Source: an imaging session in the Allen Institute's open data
# A motor cortex neuron that is paid to fire, and fires hardest once the drinking stops

In this session, one neuron in a mouse's motor cortex controlled a water port. When the cell was active during a trial, the port slid towards the mouth. The mouse earned 52 rewards in 77 trials, so the arrangement worked. Yet the neuron produced only a tenth of its calcium signal during those trials. Its great bursts came about half a second after the mouse had finished drinking, when they could earn nothing and only delayed the next chance of water.

Those bursts point to a circuit organised around the stages of the animal's behaviour: waiting, approach, drinking and whatever follows drinking. The reward rule was laid on top of that organisation and, in 23 minutes, did not measurably raise the neuron's output during trials. The measurements below come from one session in one mouse. Other work is named where it is used, and the mechanisms are proposals.

## The circuit and the task

The cells lay 125 µm deep in primary motor cortex, at the top of layer 2/3, in a seven-month-old female mouse. Excitatory neurons here combine input from sensory cortex, thalamus and one another, and pass the result to the deeper layers that send commands out of the cortex. They carried the calcium indicator GCaMP6s. Twenty-one hand-picked cells were imaged about 19 times a second, during 3.5 minutes of rest and later during the task. One was the conditioned neuron. I call the other 20 its neighbours, although their distances from it are unknown.

Activity is given as the percentage rise in fluorescence over a cell's baseline (ΔF/F). A "burst" is a rise above 100%, and a "large burst" one above 300%. This signal favours groups of spikes. Under typical population imaging conditions, often fewer than one in ten single spikes is detected (Huang and colleagues, 2021, eLife), so a quiet cell need not be silent.

Each trial began with the port withdrawing and a sound cue. Whenever the conditioned neuron's fluorescence exceeded a threshold, the port stepped closer, faster for a brighter signal. Nine steps within ten seconds made a hit, and a lick then released water. The next trial could not begin until the cell had quietened. Steps followed the fluorescence by less than a tenth of a second, and a reconstruction of this rule from the cell's signal reproduces 75 of the 77 outcomes.

The protocol also scheduled a blue-light pulse of variable length after every trial. It is logged as photostimulation, and the mouse had been injected with an unnamed virus, but the records do not say where the light was aimed or what it was meant to activate. It coincided with an abrupt 4% dip in the recorded signal, which looks instrumental and has been allowed for.

Mice typically learn this task within minutes. In a larger study, the conditioned neuron's activity rose 2.2-fold by the fortieth trial while most surrounding cells changed little (Daie and colleagues, 2026, bioRxiv preprint).

## The conditioned neuron marks the end of drinking

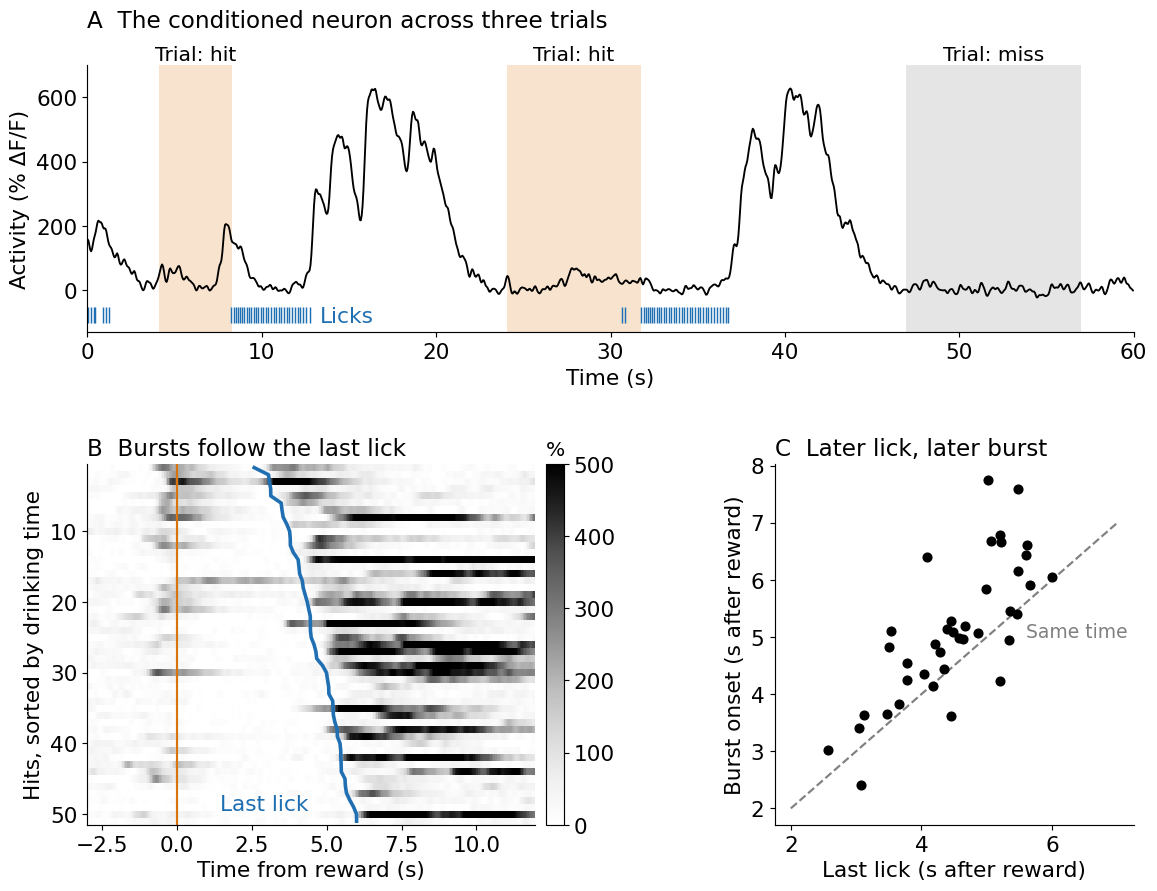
Trials took up 40% of the session but held only 10% of the neuron's summed activity. The stretches between the end of drinking and the next cue took up 29% and held 74%. The cell averaged 19% above baseline in trials and 190% after drinking. Even at rest, before the task, it had averaged 35%.

The rules exaggerate this contrast, since a trial starts only when the cell is quiet and ends as soon as it has done enough. But the difference remains in windows of equal length. The cell averaged 68% in the two seconds around reward, its best moment in the trial, and 170% in the two seconds after the last lick.

A burst followed 39 of the 51 rewards whose aftermath was fully recorded, and 25 of these bursts were large. After-drink bursts had a median peak of 380% and lasted 3.6 seconds, with the longest running for 26 seconds. Bursts within trials peaked at 190% and lasted 1.8 seconds.

Their timing points to the trigger. The mouse licked about seven times a second, for anywhere between 2.6 and 6.0 seconds. The burst began a median of 0.47 seconds after the last lick, and each extra second of drinking delayed it by 1.09 ± 0.15 seconds. Burst onset tracked the last lick with a rank correlation of 0.77, beyond any of 5,000 shuffles. It did not track the end of the blue-light pulse (0.00), and nearly half of the bursts began with the light still on. The after-drink burst is therefore neither a fixed-delay response to water nor a rebound from the light. Slow brain displacement explained only 6% of the cell's variance.

This activity would have been more than adequate for the task. Had the port been listening, 37 of the 51 after-drink periods would have brought it home, in a median of 1.2 seconds. Real hits took 5.9 seconds. Instead, waiting for the cell to quieten consumed 4.9 minutes, a fifth of the session.

Daie and colleagues also saw the conditioned neuron delay the next trial, and found activity in the wider population that was locked to the end of drinking. They attributed the conditioned neuron's signal just after reward to activity lingering from the trial. In this cell the later burst is a separate event: the signal usually falls back near baseline during drinking and then rises afresh.

Drinking was not strictly required. The cell reached 440% at rest. Large bursts also followed 4 of the 25 misses, although all four began within two seconds of the light going off, so the light may have had a part in those. My guess is that the cell takes part in an action that usually follows a drink but can occur at other times, such as wiping the face or resettling the forelimbs. No body movements other than licks were available to test this.

## Rewards came from brief bursts or from a trickle

The neuron's winning efforts ranged from a sharp burst to a trickle. In 30 of the 52 hits it produced a burst, and these trials took a median of 4.8 seconds. Only 2 of the 25 misses contained one. In the other 22 hits the cell never doubled its brightness, and the port crept in over a median of 7.7 seconds. The first two trials in the figure above show one of each.

The slow route was open because the threshold sat only 22 to 46% above baseline, while the signal jittered by about 20% from frame to frame. A slight lift let that jitter cross the threshold repeatedly. The decisive lift appears to have come from the cell itself, rather than from the glow of surrounding axons and dendrites. The cell averaged 19% in slow hits against 10% in misses, while the signal shared by its neighbours hardly differed, at 15% against 14%. Seventeen of the 22 slow hits contained a rise above 50%, as did only 4 of the 23 misses without a burst. Even slow rewards thus usually followed a modest event in the conditioned cell, probably a few spikes.

## Drinking quietens the local circuit

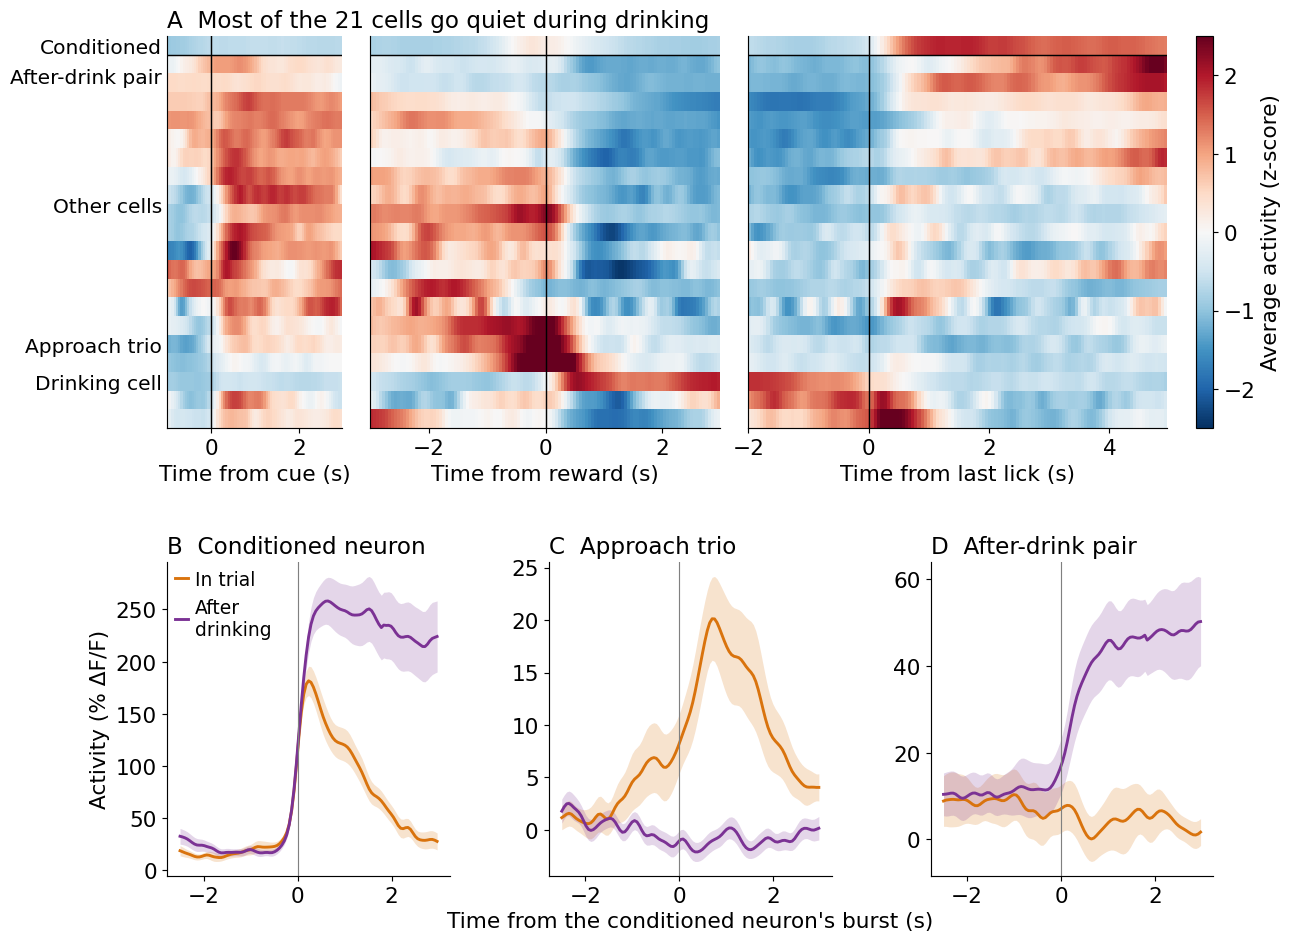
The top panel shows each cell's average activity, scaled to its own range. Fourteen neighbours brightened in the second after the cue. Most of that was a rise of about 9% shared across the field, and only two cells responded beyond it. The cue response may therefore belong largely to the surrounding mesh of fibres, and reflect arousal or movement as much as sound.

The larger change came with water. Thirteen of the 20 neighbours were significantly dimmer late in the drink than during trials. Five remained so once the shared signal was removed. Distinct calcium transients, which background glow does not readily imitate, fell from an average of 4.5 to 1.8 per cell per minute, with lower rates in 16 of the 20 cells. The blue light was not responsible. The rate was already down to 1.5 before the light came on, and it stayed at 4.4 when the light followed a miss.

One neighbour clearly did the opposite. This drinking cell switched on about 0.2 seconds after the water and averaged 33 percentage points above its trial level, although it responded strongly to only 18 of the 52 rewards.

The cells therefore took turns. On average, the conditioned neuron reached half of its pre-reward rise 0.7 seconds before the water, a lead that the task itself imposes. A trio of neighbours rose at about 0.4 seconds before, and then came the drinking cell and the general lull. After the last lick, the conditioned neuron and the busiest neighbour were halfway up at 0.4 seconds. A further pair followed at 0.7 and 2.1 seconds.

Steady licking is evidently not what most of these cells do. Its rhythm is known to be generated in the brainstem, and this patch of cortex may lose its drive, or be inhibited, if the rest of the body holds still. Signals that anticipate the end of a licking bout exist elsewhere: cerebellar Purkinje cells change their firing hundreds of milliseconds beforehand (Gaffield and colleagues, 2022, eLife). The conditioned neuron usually rose after the last lick, which fits the start of the next action better than a command to stop.

## One neuron keeps two kinds of company

The two kinds of burst occurred against different backgrounds, as the lower panels show. Around the 29 bursts within trials, the approach trio rose by 14 percentage points beyond the shared signal, while the after-drink pair fell by 5. Around the 42 bursts in the after-drink periods, the pair rose by 28 points and the trio fell by 2.

These groups were picked from the same recording, but the pattern across all 20 neighbours agrees. It repeated between alternate bursts of the same kind, with correlations of 0.64 within trials and 0.39 after drinking. Between the two kinds, the correlation was −0.17.

The conditioned neuron does not appear to drive either group. The trio rose almost as much before rewards won without a burst as before those won with one, by 11 against 14 points. It probably responds to the arriving port or to the preparation to lick. The pair rose after the last lick, as the conditioned neuron did, but the size of their responses did not follow the size of its burst (correlations of −0.04 and 0.10).

Coupling was weak in general. Pairs of cells correlated at 0.09 on average during the task, and at 0.43 at most. The conditioned neuron averaged only −0.02, but that reflects its great bursts between trials, which few neighbours shared. Within trials it was an ordinary member of the circuit, at 0.08 against 0.10 for all pairs. Its two closest partners at rest, with correlations near 0.4, lost that relationship in the task, although the rest period held only seven of its bursts.

The likeliest picture is a cell that is recruited in two behavioural states, possibly by different inputs. If so, reinforcing the pattern that precedes water need not touch the much stronger one that follows it.

## A large burst is followed by a late, weak trial

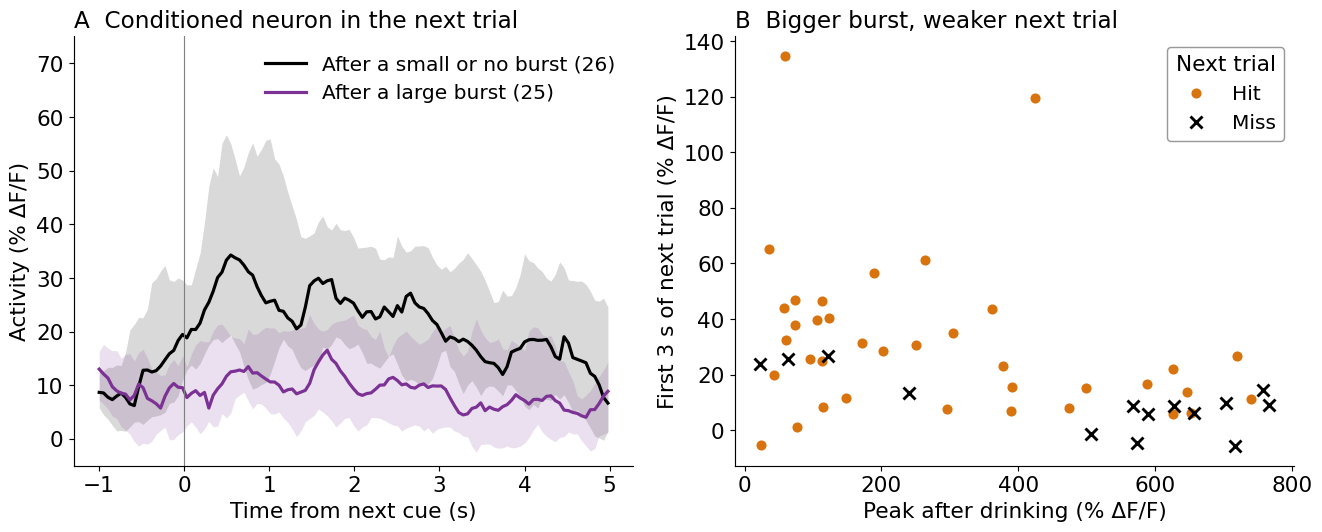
After a large after-drink burst, the neuron barely responded to the next cue. Its median activity over the first three seconds was 10%, against 30% after a small burst or none. The lines show medians, and the shading the middle half of trials. Across 51 pairs of trials, bigger bursts predicted weaker starts with a rank correlation of −0.48, stronger than in any time-shifted pairing.

The effect was specific to this cell. No neighbour showed a significant relationship, and it survived allowance for the shared signal, focal depth and time in the session. The mouse succeeded on 15 of 25 trials after a large burst and on 22 of 26 otherwise, a difference that is only suggestive (p = 0.06).

Fatigue of the cell is an attractive explanation. In cortical pyramidal neurons, calcium entering during a burst opens potassium channels that produce a slow after-hyperpolarisation and curb further firing, as shown in layer 5 (Roshchin and colleagues, 2020, Scientific Reports). Many seconds of intense firing might leave this neuron harder to recruit.

The session cannot establish that. Large bursts also lengthened the wait from last lick to cue, from 4.6 to 11.2 seconds, and with the wait taken into account the correlation shrinks to an insignificant −0.16. Trials that followed a miss, with no large burst to recover from, also began fairly weakly, at 15%.

An equally good reading is that the cell's after-drink drive lasts several seconds, and that a prompt cue catches it while a late one does not. Trials that began within six seconds of the last lick opened at 33%, and later ones at 10%. Five times the cue came so promptly that a modest burst, within three seconds of the last lick, fell inside the new trial. All five were hits.

## The recovery in performance is partly drift

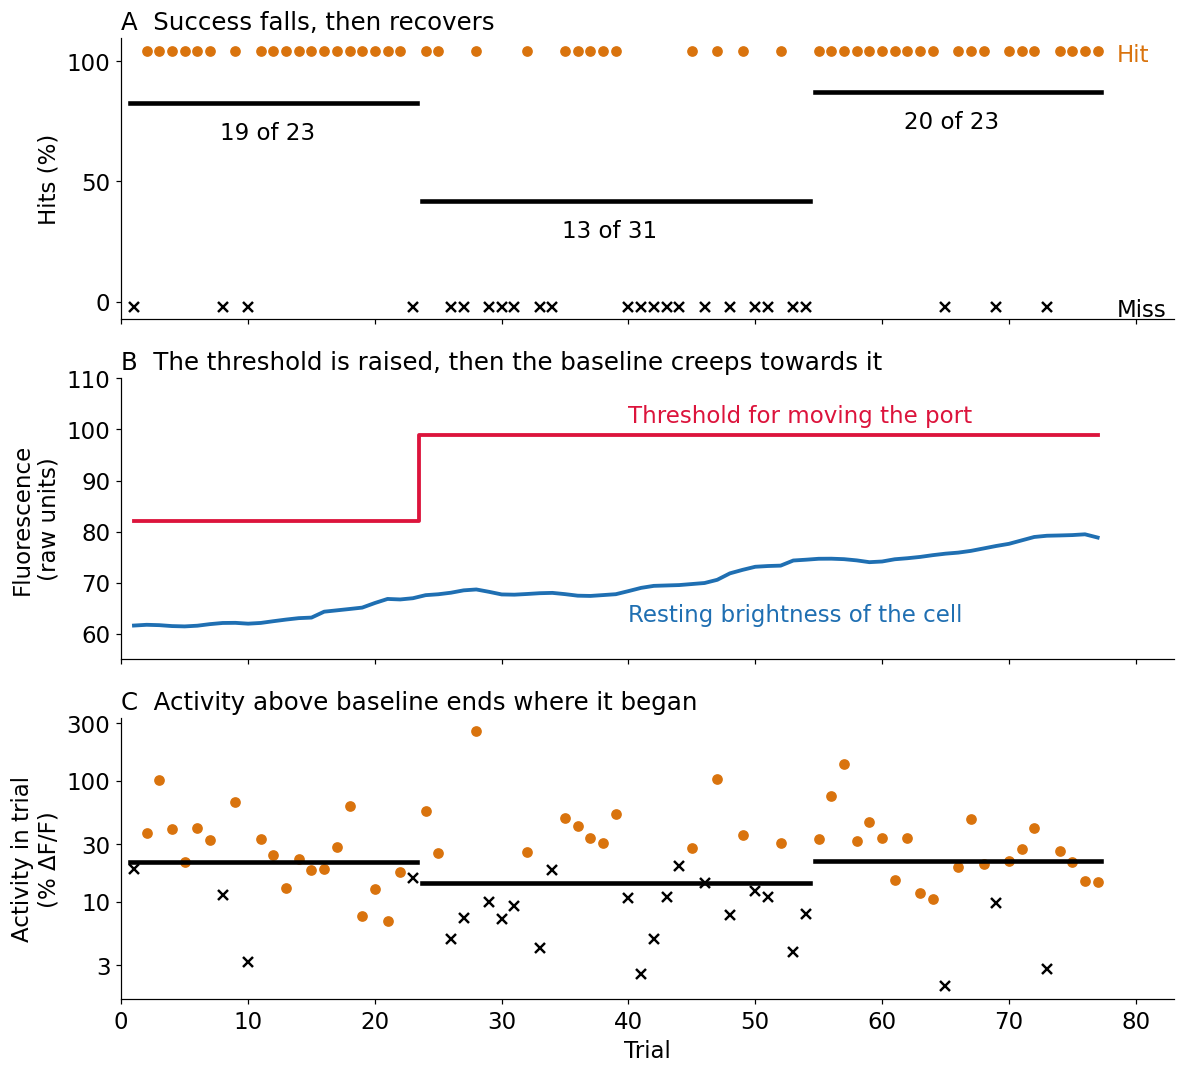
The mouse hit on 19 of the first 23 trials. The threshold was then raised by 21%, and success fell to 13 of the next 31. With the old threshold, the same activity would have won 28 of them. In the final 23 trials, a stretch I marked off by eye, the mouse recovered to 20 hits.

This looks like a neuron learning to meet a higher demand. But its activity above baseline, the bars in the bottom panel, had medians of 21%, 14% and 22% in the three stretches, with no trend across trials (rank correlation −0.08). Nor did it rise over the first 40 trials, where learning is usually seen.

The after-drink bursts were there from the first reward and were not trained away, despite the time they cost. Across all rewards their size showed no trend (0.01). The large ones, however, grew from a median peak of 490% in the first stretch to 690% in the last, which could reflect stronger firing or a slow change in how the cell was imaged.

The cell's resting brightness also changed, climbing by 28% over the session. Because the threshold was fixed in raw brightness, the task became steadily easier. Giving the struggling middle trials the baseline of the late ones raises their hits from 13 to between 19 and 22 out of 31. Drift alone can therefore supply roughly 40 to 65% of the recovery. The remainder could be chance, renewed engagement or a modest real adjustment.

The brightening was widespread. Of the 19 neighbours with a measurable baseline, 17 also brightened, and the median change was 10%. That favours a slow optical or tissue change. The conditioned neuron's rise was among the largest, however, so some increase in steady, low-rate firing cannot be excluded.

## What this session adds

An experimenter who chooses a neuron for conditioning also chooses its existing job. This one belonged most strongly to the moment after drinking, among cells that mostly fell quiet while the tongue worked. It supplied enough activity in trials to collect two thirds of the rewards, helped by a low threshold and a rising baseline, while its strongest output stayed tied to the animal's own sequence of actions.

Sixteen warm-up trials, for which there are no traces, came just before, so some learning may already have taken place. Over the trials that were recorded, reward did not move the neuron's great burst to where it would have paid. One possible reason is timing. That burst typically arrived about five seconds after a reward and hardly ever in time to cause one, so a rule that strengthens whatever precedes water would have had little hold on it.

